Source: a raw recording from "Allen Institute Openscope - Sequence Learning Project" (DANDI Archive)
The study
Head-fixed mice on a running wheel passively watched three 2 s natural movie clips (A, B, C) while two-photon microscopy imaged four visual cortical areas at two depths each. Training sessions repeated A-B-C for 50 min, then showed random order for 20 min. The study asks whether cortical neurons come to predict a learned sequence, and whether this is common to several areas.

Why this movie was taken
It is one recording of many, not chosen for its content, so it may be uneventful. Awake male mouse 686381 (132 days; Cux2-CreERT2;Camk2a-tTA;Ai93) expresses GCaMP6f in upper-layer excitatory neurons; it brightens when a cell fires. Area AM, 281 µm deep, 60 min into a training session (two earlier ones), in the random-order part. Left: fluorescence, fixed contrast. Right: dF/F against each pixel's clip median, 0% black to +30% white, smoothed more; flickering speckle is noise. Pixels 1.19 µm; 142 frames over 59.33 s (about 0.42 s apart), each averaging 4 raw frames, so fast events are blurred. Motion-corrected by the authors. Clips or grey screen change every 2 s; grey starts at 20.8, 30.8, 38.8, 42.8 and 58.8 s. Running: mainly about 39-45 s and from about 57 s, slight at 3-9 s.

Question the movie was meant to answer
Which cells, if any, change brightness, when, and does this relate to the clips, the grey screen or running?

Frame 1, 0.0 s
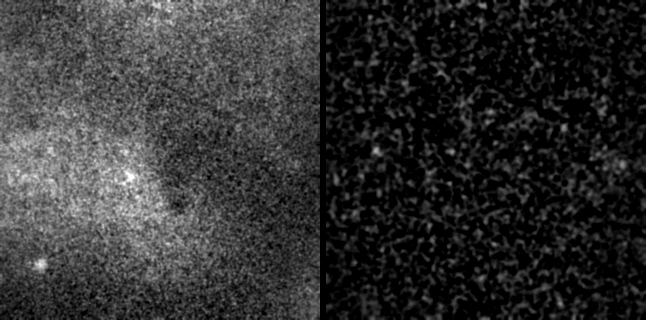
The tissue is area AM, a higher visual area of mouse cortex, imaged 281 µm down, around the lower part of layer 2/3. Its Cux2-lineage excitatory neurons receive input from primary visual cortex, thalamus and other cortical areas, along with arousal signals linked to running. When one of them spikes, calcium enters through voltage-gated channels and binds GCaMP6f, which brightens within tens to hundreds of milliseconds and fades over roughly a second or less, so a brief burst should span only one to a few of these averaged frames. The random clip order lets the experiment ask whether cells follow image content, the switch to grey, running, or a violated expectation after A-B-C training.

At this moment the population looks mostly quiet. Two compact bright sources, probably cell bodies, stand out from a diffuse glow of dendrites, axons and out-of-focus cells, yet neither rises clearly in dF/F, so their brightness is baseline calcium or strong indicator expression rather than a new response. The dimmer tissue beside the glow probably lies under a blood vessel or expresses less indicator. Two small dF/F spots, one within the glow toward the left and a weaker one just above the brighter source, could be weakly active cells, but a single frame cannot separate them from noise.

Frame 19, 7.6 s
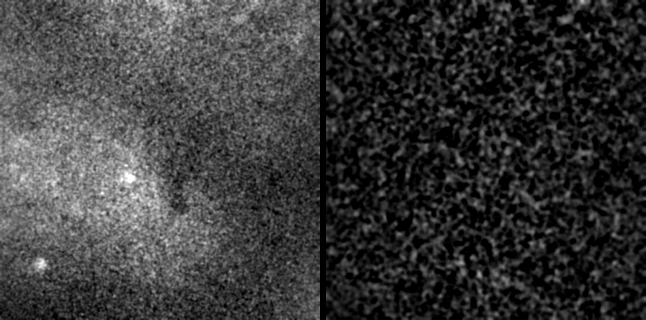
Two neurons produce separate calcium transients, a sparse pattern typical of upper-layer excitatory cells in other recordings. A cell in the upper left begins to brighten at 1.7 s, peaks at 2.1 s and stays raised to 3.8 s, which suggests several spikes or renewed firing, since one short burst should mostly have faded. A second cell, at the left edge of the field, passes the 30% ceiling at 5.0 s, is still bright at 5.5 s and is gone by 6.3 s, as expected for a brief, strong burst.

The first cell peaks about 1.4 s into a clip and before the slight running; the second rises just after the 4.8 s clip change and during the running. One event each cannot tell image drive from arousal or spontaneous firing. The left-hand spot seen at 0.0 s reappears weakly in the same place at 6.3-7.2 s, so a real cell is now more likely.

The field-wide dF/F dips at 2.5 and 6.3 s both come late in a clip and lower bright and dim tissue by nearly the same absolute amount while local structure keeps its contrast. That fits changing stray light from the screen better than brain motion or shared silencing. The two steady sources remain at baseline.

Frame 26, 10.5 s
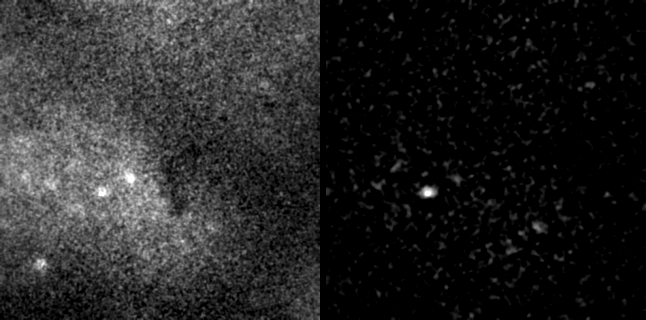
Two more neurons produce calcium transients, again one at a time. A cell below and to the right of centre is bright at 9.3 s, having been near baseline at 8.4 s. It falls to a faint trace by 9.7 s, as expected for GCaMP6f clearing after a few spikes, and is still weakly raised at 10.5 s, perhaps from a few further spikes. A second cell, beside the brighter steady source and about 36 µm from it, jumps from near baseline at 10.1 s to the 30% ceiling at 10.5 s, so it has probably just fired a burst.

The first transient appears about 0.5 s after the 8.8 s clip change, and the second about 1.7 s into the same clip. They could follow different image content, but single events cannot rule out spontaneous firing. The second comes after the slight running ended, so it needs no ongoing locomotion.

A faint ring-shaped cell body at upper right also appears at 10.5 s. Local structure is slightly crisper in this frame, so a small focus shift or a very weak transient could explain it. The lower overall brightness late in the clip does not itself indicate lost focus.

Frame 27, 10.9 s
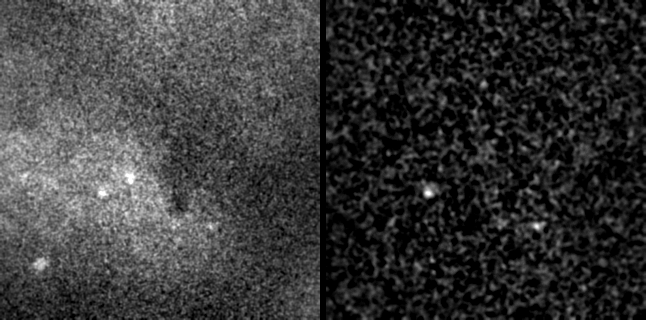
The neuron beside the brighter steady source is already clearing calcium. Its dF/F signal shrinks from the ceiling-level peak at 10.5 s to a smaller, weaker spot, as expected after a brief burst without sustained firing. The cell below and right of centre instead goes from a weak, diffuse rise to a brighter, compact core. It probably fired a few more spikes after its 9.3 s event, since its rise exceeds that of the surrounding tissue. Because it was already raised before the 10.8 s clip change, the new clip need not have triggered it.

The weak dF/F rise across the field, dim tissue included, is too uniform to suggest shared firing. It comes right at the clip change and adds about the same absolute brightness everywhere, so stray light from a brighter first image is the likelier cause, though a small neuropil response to the new clip cannot be excluded. The ring-shaped cell at upper right fades as local structure returns to its usual contrast, which favours a slight focus shift over a spike-driven transient.

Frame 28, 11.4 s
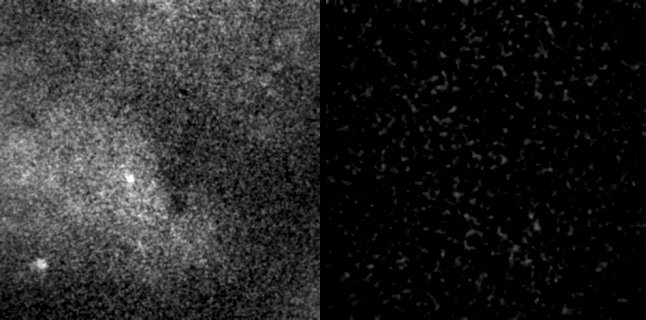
Both recently active neurons lose most of their calcium signal, but not equally. The cell beside the brighter steady source, a compact dF/F peak at 10.9 s, is now indistinguishable from the tissue around it, so its calcium has cleared within about one averaged frame, plausible for GCaMP6f once firing stops and calcium is pumped out. The cell below and right of centre falls from about 15% to 9% above its surroundings, a weak residue the speckle nearly hides, and so clears more gradually.

The abrupt drop of dF/F across the whole field exaggerates both decays to the eye. It lowers dim and bright tissue by a similar absolute amount, leaves local structure at normal contrast, and follows the start of this clip just as at 5.5 s, when the same clip was shown. Stray light from a darkening image is therefore likelier than an axial shift, and the drop should not be read as population-wide inhibition.

The two steady sources remain visible. No new cell stands out about 0.6 s after the 10.8 s clip change, so this clip evokes no clear response here yet.

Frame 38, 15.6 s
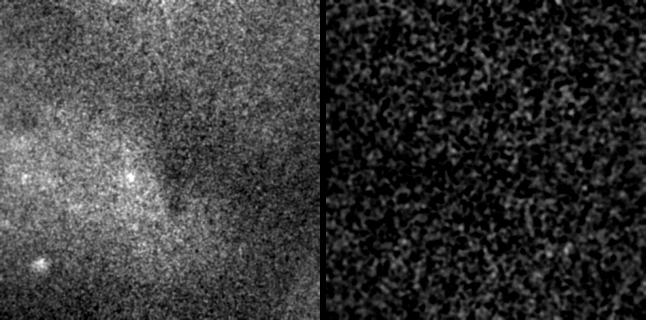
The imaged neurons stay mostly quiet from 11.4 to 15.6 s: no cell body produces a clear calcium transient in these frames, even though new clips begin at 12.8 and 14.8 s. With no running here, this fits sparse firing in upper layers. It also means that a clip change alone does not reliably recruit a visible group of cells. Weak firing could be missed: in Cux2 GCaMP6f mice, events of one or two spikes mostly go undetected in wide-field-of-view imaging (PMC8060029).

By 15.6 s dF/F has risen across the whole field, including the dim tissue, after smaller ups and downs since 11.4 s. The clips differ: the one begun at 12.8 s dims the field after its first frame, as the same clip did from 10.8 s, whereas the one begun at 14.8 s brightens it. Stray light following each clip's brightness explains this better than axial motion or synchronous spiking, although diffuse clip-driven neuropil activity remains possible.

A slightly brighter dF/F spot at lower right could be a weakly active cell, but it barely exceeds the speckle. The two steady sources remain at baseline.

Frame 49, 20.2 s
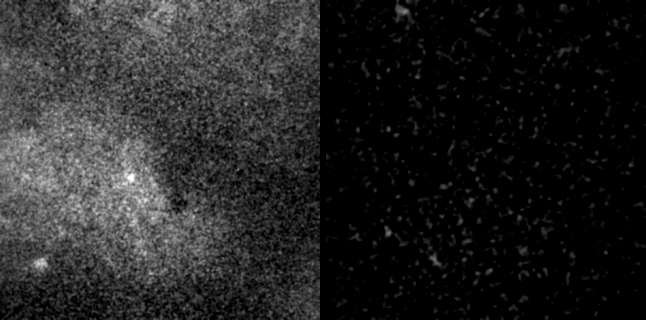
A neuron at the left edge of the field fires strongly. It is at baseline at 15.6 s, passes the 30% dF/F ceiling by 16.0 s, holds it through 16.8 s, then falls through about 24%, 21% and 16% before it is lost by 18.5 s. More than 2 s of raised calcium suggests a sustained burst, perhaps with later spikes, followed by clearance. It lies about 27 µm above the cell that fired at 5.0 s, so it is a separate neuron. The mouse is not running now, so locomotion is not required, and the rise comes about 1.2 s into a clip rather than just after a change. Image content or spontaneous firing fits better than a fixed response to clip onset.

A weak spot below this cell, at 16.4 and 17.7 s, and another up and left of the brighter steady source at 16.0-16.4 s may be further cells with few spikes. Near the top edge an irregular patch stands out at 19.8-20.2 s, possibly a new weak transient.

Dim tissue shares the field-wide swings, high at 15.6, 17.3-17.7 and 19.4 s, early in clips. Stray screen light following each clip's brightness is the simplest explanation, with neuropil drive possible.

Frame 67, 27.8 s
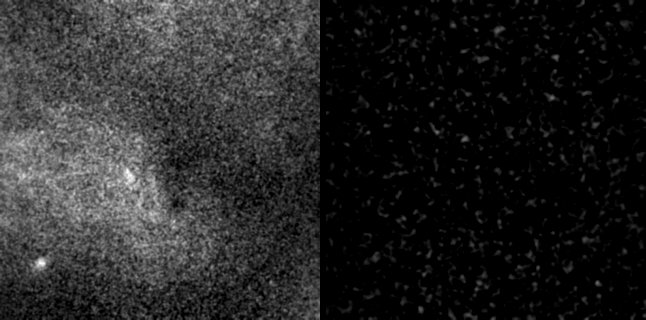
The neuron at the brighter "steady" source now fires. Its dF/F is near baseline at 24.0 s, passes the 30% ceiling at 24.4 s, stays there at 24.8 and 25.2 s, and is nearly gone by 25.7-26.1 s, as expected for a strong burst followed by calcium clearance. The source is therefore an active cell, not just a constant bright object. The burst starts late in one clip, before the 24.8 s change, and without running, so the new clip did not trigger it. The 10.5 s event lay about 36 µm away and belongs to another cell.

The cell that fired at 9.3 s is active again, more weakly, at 25.7-26.9 s; a spot above it at 25.2 s may be a neighbour.

A cell well left of the central source brightens weakly at 21.0 s, within about 0.4 s of the switch to grey; one small event cannot establish a response. Meanwhile the field stays close to its median brightness through the 2 s of grey, dim tissue included, then resumes large swings once clips return. That supports stray light from changing images over axial motion or synchronous spiking.

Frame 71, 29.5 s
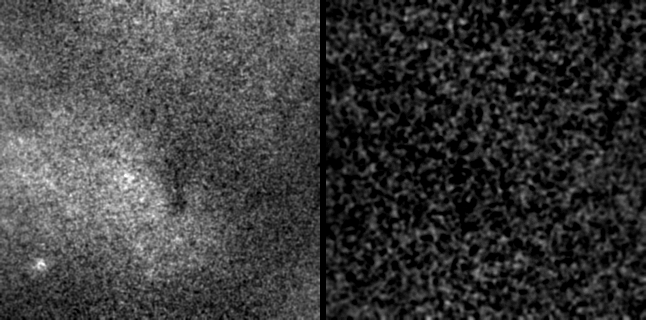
No neuron fires a clear burst in this interval. The clip change at 28.8 s recruits no visible cell body by 29.5 s, about 0.7 s later, so this clip onset evokes no detectable response here. The mouse is not running, so sparse, quiet activity is the simplest reading, although a few isolated spikes could be lost in the speckle.

The whole field instead swings from low dF/F at 28.2 s, late in the previous clip, to clearly raised at 29.0 and 29.5 s, early in the new one. Dim and bright tissue gain a similar absolute brightness, and at 29.5 s local structure has its usual contrast; the bright cell bodies look weaker mainly because the background around them has risen. The same clip raised the field in the same way when it began at 14.8 and 16.8 s. That repeat favours stray screen light over an axial brain shift. Neuropil drive by the clip could contribute, but it should scale more with the labelled tissue.

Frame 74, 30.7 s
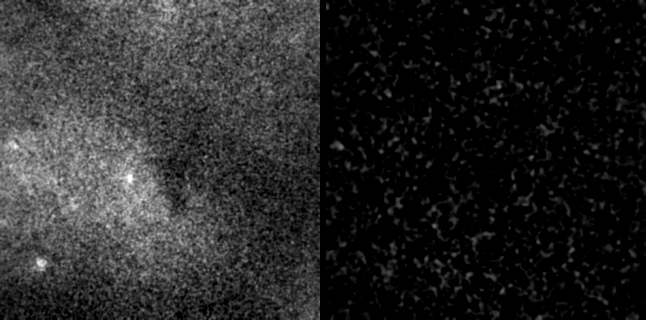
A neuron at the left edge fires again, the cell that was strongly active at 16.0-18.1 s. Its dF/F is lost in the speckle at 29.9 s, forms a bright compact spot at 30.3 s, and leaves only a faint trace at 30.7 s, as expected for a short burst followed by calcium clearance. The mouse is not running, and the peak precedes the grey screen at 30.8 s, so neither is needed to trigger it. It comes about 1.5 s into clip B, and its earlier event began about 1.2 s into the same clip. That repeat hints at tuning to a late moment of B, but the cell stayed silent there in three other showings of B so far, so any such response is unreliable. The cell active at 5.0 s is a different neuron.

The field meanwhile darkens as it does late in each clip, while local structure keeps nearly the same contrast. Light from the screen explains this better than a change of focus, and neither explains a transient confined to one cell body.

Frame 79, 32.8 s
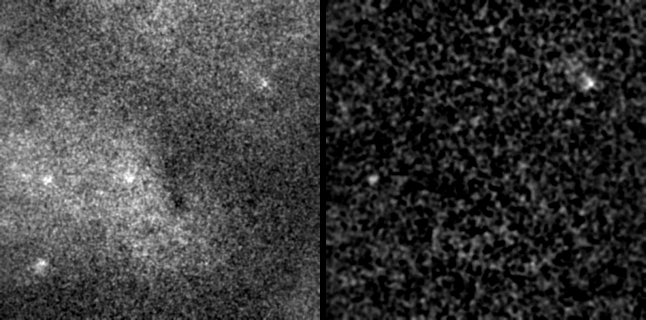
Two neurons become active late in the grey screen, about 1.6 s after it began and without running. A cell at upper right is lost in the speckle at 32.0 s, is compact and close to the 30% ceiling by 32.4 s, and is still raised at 32.8 s, so it has probably fired a burst. A diffuse dF/F band runs up and left from it, perhaps dendrites, neuropil or an out-of-focus neighbour. Left of the brighter steady source, a patchy rise at 32.4 s becomes a compact spot at 32.8 s, a second cell. Part of that patch lies about 31 µm nearer the steady source, where a different cell brightened weakly at 21.0 s just after an earlier switch to grey; it is faintly raised at 31.6 and 32.4 s.

Because these rises precede the next clip change at about 32.8 s, that clip cannot have triggered them. Spontaneous firing, a delayed response to grey or expectation of the next clip all remain possible.

The whole field also brightens slightly, but these local peaks far exceed the shared rise and the two steady cells stay distinct, which favours real calcium transients.

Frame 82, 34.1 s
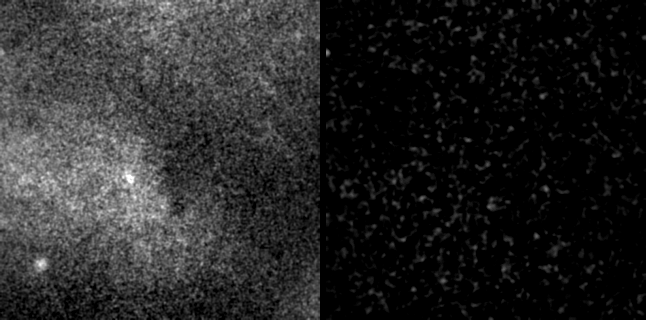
A third neuron fires briefly, just below and left of the lower-left steady cell: it is at baseline at 32.8 s, forms a compact dF/F spot at 33.2 s and is lost by 33.7 s, as expected for a short burst. It stands out while the whole field dims and its steady neighbour stays at baseline, so a focus or light change explains it poorly. The peak comes about 0.4 s after the grey-to-clip change, without running. An onset response is plausible, but one event cannot exclude spontaneous firing.

The two cells active late in grey clear their calcium. The upper-right cell leaves a weak trace at 33.2 s, while the cell left of the central steady source is already lost. Because both steady cells remain distinct, firing has probably stopped, though the dimming may hide residual signal. Neither shows renewed firing during this clip.

A tiny spot at the upper left edge at 34.1 s may be a partly visible active cell or an edge effect of motion correction.

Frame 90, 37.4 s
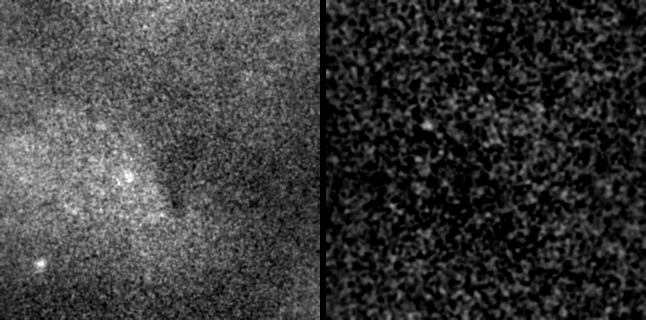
One neuron fires, up and left of the central steady cell. It is at baseline at 35.8 s, forms a compact dF/F peak at 36.2-36.6 s, when its cell body also appears in the fluorescence, and is weaker but still raised at 37.0 and 37.4 s. That tail, about 0.8 s after the peak, outlasts many earlier events, so a burst followed by a few more spikes is likely; the cell remains about 15% above its surroundings at 37.4 s, beyond the shared field rise. Its split shape at 37.0 s is probably motion between averaged frames.

The cell peaks while the field dims, so a light-level change explains it poorly. The mouse is not yet running, and the peak comes 1.4-1.8 s into the 34.8 s clip, before the 36.8 s change. Clip content or spontaneous firing therefore fits better than an onset response.

The field rises at 35.3 and 37.4 s, early in both clips, and falls to its lowest point late in the first, with no cell newly firing. As in earlier showings of the same clips, this follows the images on the screen, so stray light is likelier than axial motion; neuropil drive remains possible.

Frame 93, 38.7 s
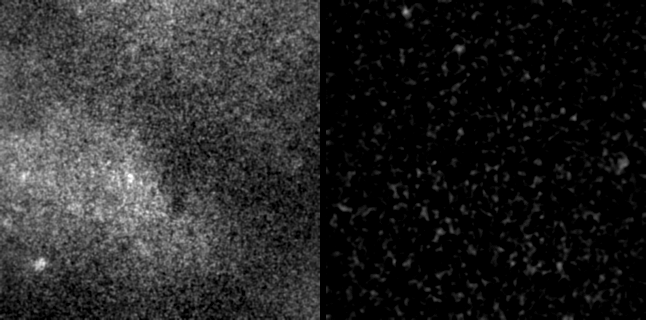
The neuron up and left of the central steady cell clears its calcium: its dF/F peak weakens by 37.9 s and is nearly lost in the speckle by 38.3 s. This completes a decay of about 2 s and fits the end of firing, although a small residue may persist.

At 38.7 s three local dF/F rises stand out: one near the top edge, one below and right of it, and a broader, cell-sized patch near the right edge. They may be neurons starting to fire, but each is weak. The top-edge patch lies where a weak patch appeared at 20.2 s, so a real cell there is the best supported of the three. The rest of the field, dim tissue included, is dim, as it was late in earlier showings of this clip; local structure keeps its contrast, so a focus shift is not needed to explain the dimming.

The frame falls almost at the change to grey at 38.8 s and just before the main running, so an established response to either is unlikely. The dimming should not be read as inhibition.

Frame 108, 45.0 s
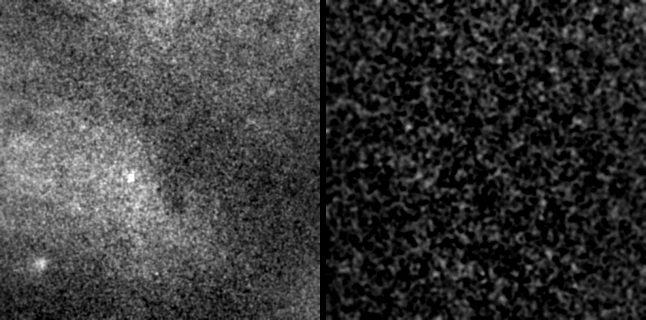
Several neurons fire in turn during the main run, making this one of the busier stretches so far. An upper-right cell, about 20 µm from the one active at 32.4 s, is bright at 40.4 s late in grey and weakly raised again at 43.8-44.2 s late in the next grey. A cell above the central steady one peaks at 40.8-41.2 s. The left-edge cell of 16.0 and 30.3 s fires strongly at 41.7-42.1 s, and another low on that edge is faintly raised at 41.7 s. A far-upper-right cell rises at 42.5 s, just before grey, and a cell below the glow's middle at 42.9 s.

The cell well left of the central source may be responding to grey. It rises weakly at 39.1-39.6 s, just after grey begins, is faint at 42.1 s, then climbs at 42.9 s to the ceiling at 43.3 s, about 0.5 s into the next grey. Weak rises in the two earlier greys were at the same site.

Running need not explain the extra activity: AM neurons vary in sign, and running was often linked to lower activity there (PMC8967903). The left-edge cell now fires 0.4-1.3 s into clip C, which weakens the idea of tuning to one moment of B. At 45.0 s no clear transient stands out.

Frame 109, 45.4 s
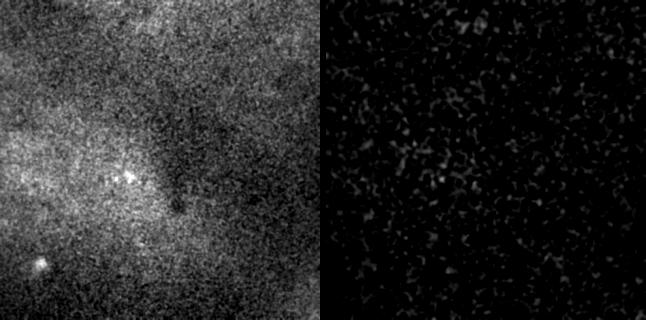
No neuron produces a clear new burst as the run ends, about 0.6 s after grey gives way to a clip at 44.8 s. dF/F falls across nearly the whole field, including the dim tissue, without any loss or gain of local contrast beyond the usual scatter. The same clip darkened the field at this moment in earlier showings, when the mouse was still. Stray screen light is therefore likelier than widespread silencing or a shift of focus as movement subsides.

A small patch near the top edge stands out weakly against this drop. It lies roughly 90 µm from the patches seen near that edge at 20.2 and 38.7 s, so it is a different structure, and it may be a neuron beginning to raise its calcium. A faint spot just left of the central steady cell, also visible in the fluorescence, barely exceeds the speckle. It is at least 50 µm from the cells that fired at 32.8 s and during the run, so it is another cell if it is real.

The new clip therefore recruits no convincing response yet.

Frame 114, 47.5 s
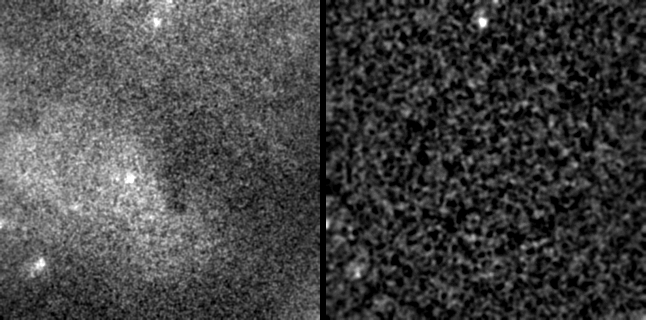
A neuron near the top edge fires, apparently in two steps. It is a faint dF/F spot at 46.3 s, compact at 46.7 s, weaker at 47.1 s, and reaches the 30% ceiling at 47.5 s as its body lights up in the fluorescence. Its activity begins before the 46.8 s clip change, so that clip did not start it, though it may have driven the stronger second burst. This cell sits where I noted a patch at 45.4 s, so that patch was probably this neuron's first weak signal.

Two more cells rise at 47.5 s, about 0.7 s into the clip: one only partly in view low on the left edge, and, more weakly, a cell just beside the lower-left steady source, close to the site active at 33.2 s. The edge cell lies about 95 µm below the left-edge neuron that fired at 16.0, 30.3 and 42.1 s, so it is not that neuron; it was faintly raised at 41.7 s.

Running has stopped, so none of this needs locomotion. The field-wide rise is the largest so far, reaches dim tissue as much as bright and leaves local contrast unchanged. It follows this clip as in earlier showings, so stray light is likely, with neuropil drive possible.

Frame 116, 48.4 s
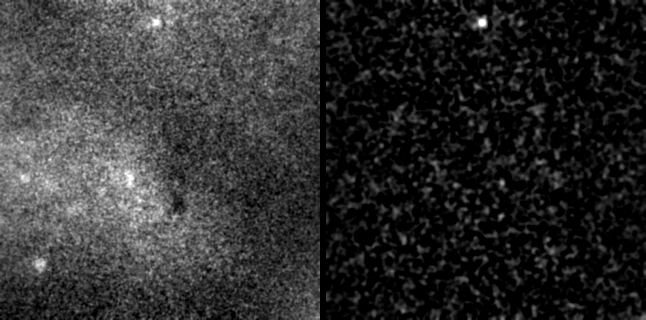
The neuron near the top edge keeps calcium high while the rest of the imaged population falls quiet. Its dF/F stays at the 30% ceiling at 47.5, 48.0 and 48.4 s, and its cell body remains bright in the fluorescence. Earlier events mostly faded within a few frames, so repeated spiking is likely, although an unusually large burst clearing slowly above the ceiling would look the same. It persists as the field dims, so shared light or focus changes explain it poorly. The firing now spans much of the 46.8 s clip without running. That suits drive by clip content, but its start before the clip still allows spontaneous activity, and earlier showings of this clip did not recruit it.

The cell low on the left edge and the one beside the lower-left steady cell are both lost by 48.0 s, consistent with brief firing. The field-wide fall again includes dim tissue and follows the clip, so it is not evidence of inhibition. A small spot near the left side in the fluorescence at 48.4 s is a steadily labelled cell visible in many earlier frames, not one newly firing.

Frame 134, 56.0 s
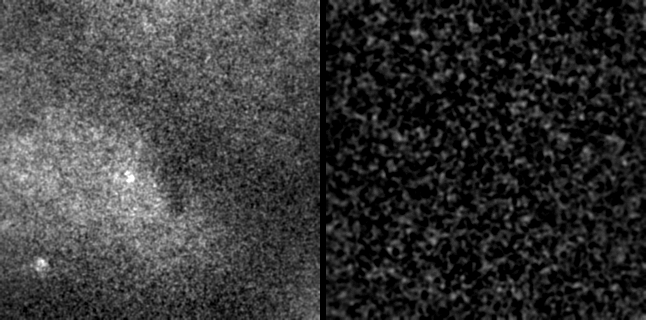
Several neurons fire at separate times without running, and the population is quiet again by 56.0 s. The top-edge neuron stays at the 30% ceiling until 50.1 s, is still bright at 50.5 s and is almost lost by 50.9 s. Nearly 3 s at that level favours repeated spiking over slow clearance. Its firing spans two successive showings of clip B and fades as clip C begins, so clip drive is possible, but it began before the first and earlier showings of B left it silent.

A small cell just left of the central source is weakly raised at 49.7-50.1 s. One to its right is moderately active at 50.9 s, its whole body showing in the fluorescence, only about 0.1 s into a clip and probably too early for that clip to have driven it. At 53.4 s the cell well left of the central source, which had fired at 43.3 s in grey, fires strongly about 0.6 s into C, the second C in a row. Grey is therefore not its only trigger; clip content, an unexpected repeat or spontaneous firing could explain this. Two weak spots below it may be one cell doubled by motion. All are gone by 54.7 s.

The field swings include dim tissue and follow the clips, so stray light remains likelier than shared firing.

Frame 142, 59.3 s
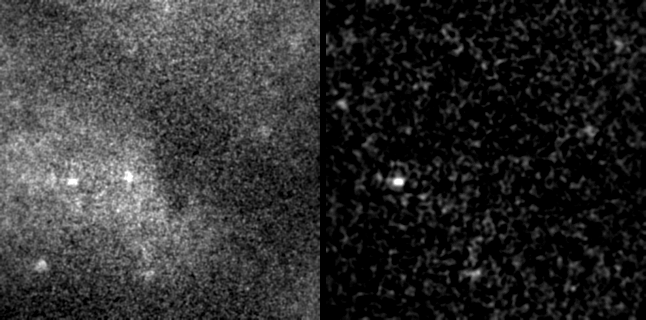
Several neurons fire one after another as the mouse starts its second run. A cell near the top edge, not the one with the long event, is weakly active at 57.2 and 57.6 s, starting about 0.4 s after the 56.8 s clip change, so onset drive and running cannot be separated. A far-upper-right cell begins to rise by 58.5 s, before grey, and peaks at 58.9 s; it also fired at 42.5-42.9 s in the first run, so a link to running is possible. A cell to the right fires clearly at 58.9 s, only about 0.1 s into grey, probably too early for grey to have driven it. Both are fainter by 59.3 s.

The cell well left of the central source then rises to the 30% ceiling at 59.3 s, about 0.5 s into grey, matching its timing at 43.3 s. It has brightened, sometimes weakly, in every grey period that began during the movie, including two at rest, though it also fired in a clip at 53.4 s. A grey preference is the strongest stimulus link here. The movie ends before its decay. A weak spot low in the field, at 57.6 and 59.3 s, is probably a real cell.

These local peaks far exceed the field change. Across this minute firing is otherwise sparse and asynchronous, with no proven link to clips or running.

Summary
Upper-layer excitatory neurons in area AM integrate visual, cortical and arousal inputs. Their spikes admit calcium, which GCaMP6f reports as brightening. In this movie they fire sparsely and mostly one at a time, with many transients gone within one or two averaged frames and a few lasting about 2 s or more. Single cells fire at 2.1, 5.0, 9.3, 10.5, 16.0, 24.4 and 30.3 s, separated by quiet stretches such as 11.4-15.6 s. Two cells become active late in grey (32.4-32.8 s), a third at 33.2 s, and another with a longer tail at 36.2 s. Several fire in turn around the main run (40.4-44.2 s). A top-edge neuron then stays near the dF/F ceiling from 47.5 to 50.1 s, probably through repeated spiking. One cell well left of the central source fires at 43.3, 53.4 and 59.3 s. Field-wide swings repeat with each clip's identity, are almost absent in grey, and change dim and bright tissue by similar absolute amounts without altering local contrast. They probably reflect stray screen light, with diffuse neuropil drive not excluded, rather than motion.

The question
This movie answers it partly. It shows which cells brighten and when, and most events fall at many delays after clip onset without following one clip. The clearest stimulus link is to grey: the cell well left of the central source rises at 21.0, 31.6-32.4, 39.1 and 43.3 s and again at 59.3 s, in every grey period that began here, averaging a peak of about 14% in grey against 3% in clips. This preference was found by searching, three of those greys overlap running, and the cell also fires during clip C at 42.1 and 53.4 s, so it needs confirmation. No clip recruits a visible group of cells at its onset. Firing looks busier around both runs, but strong events also occur at rest (16.0, 24.4, 47.5-50.1, 53.4 s). Links to clip content, running or the learned sequence remain unproven.

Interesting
1. The grey-preferring cell could signal loss of visual contrast, a light change, or an unexpected stimulus, since its strongest clip event is the second C of a C-C repeat. In a recording of the same plane five days later, with the mouse still, a cell at the matching place again peaked most in grey. Confidence is moderate for a grey preference, low for surprise. Test with all grey and repeat trials in both sessions, split by the preceding clip and by running.

2. A left-edge neuron fires three times (16.0, 30.3, 41.7 s), twice late in clip B and once in C; the 5.0 and 47.5 s edge events belong to other cells. Confidence is high that these are different cells, low for tuning. Test by aligning its events to clip and frame across all repeats, against shuffled times.

3. The top-edge neuron's activity spans two successive B clips (to about 50.5 s), unlike most events, but earlier B clips leave it silent. It could reflect recurrent drive or a brief internal state. Confidence is high that the signal is prolonged, moderate that spiking is. Test with full-rate spike inference and pupil data, and ideally cell-attached recording.

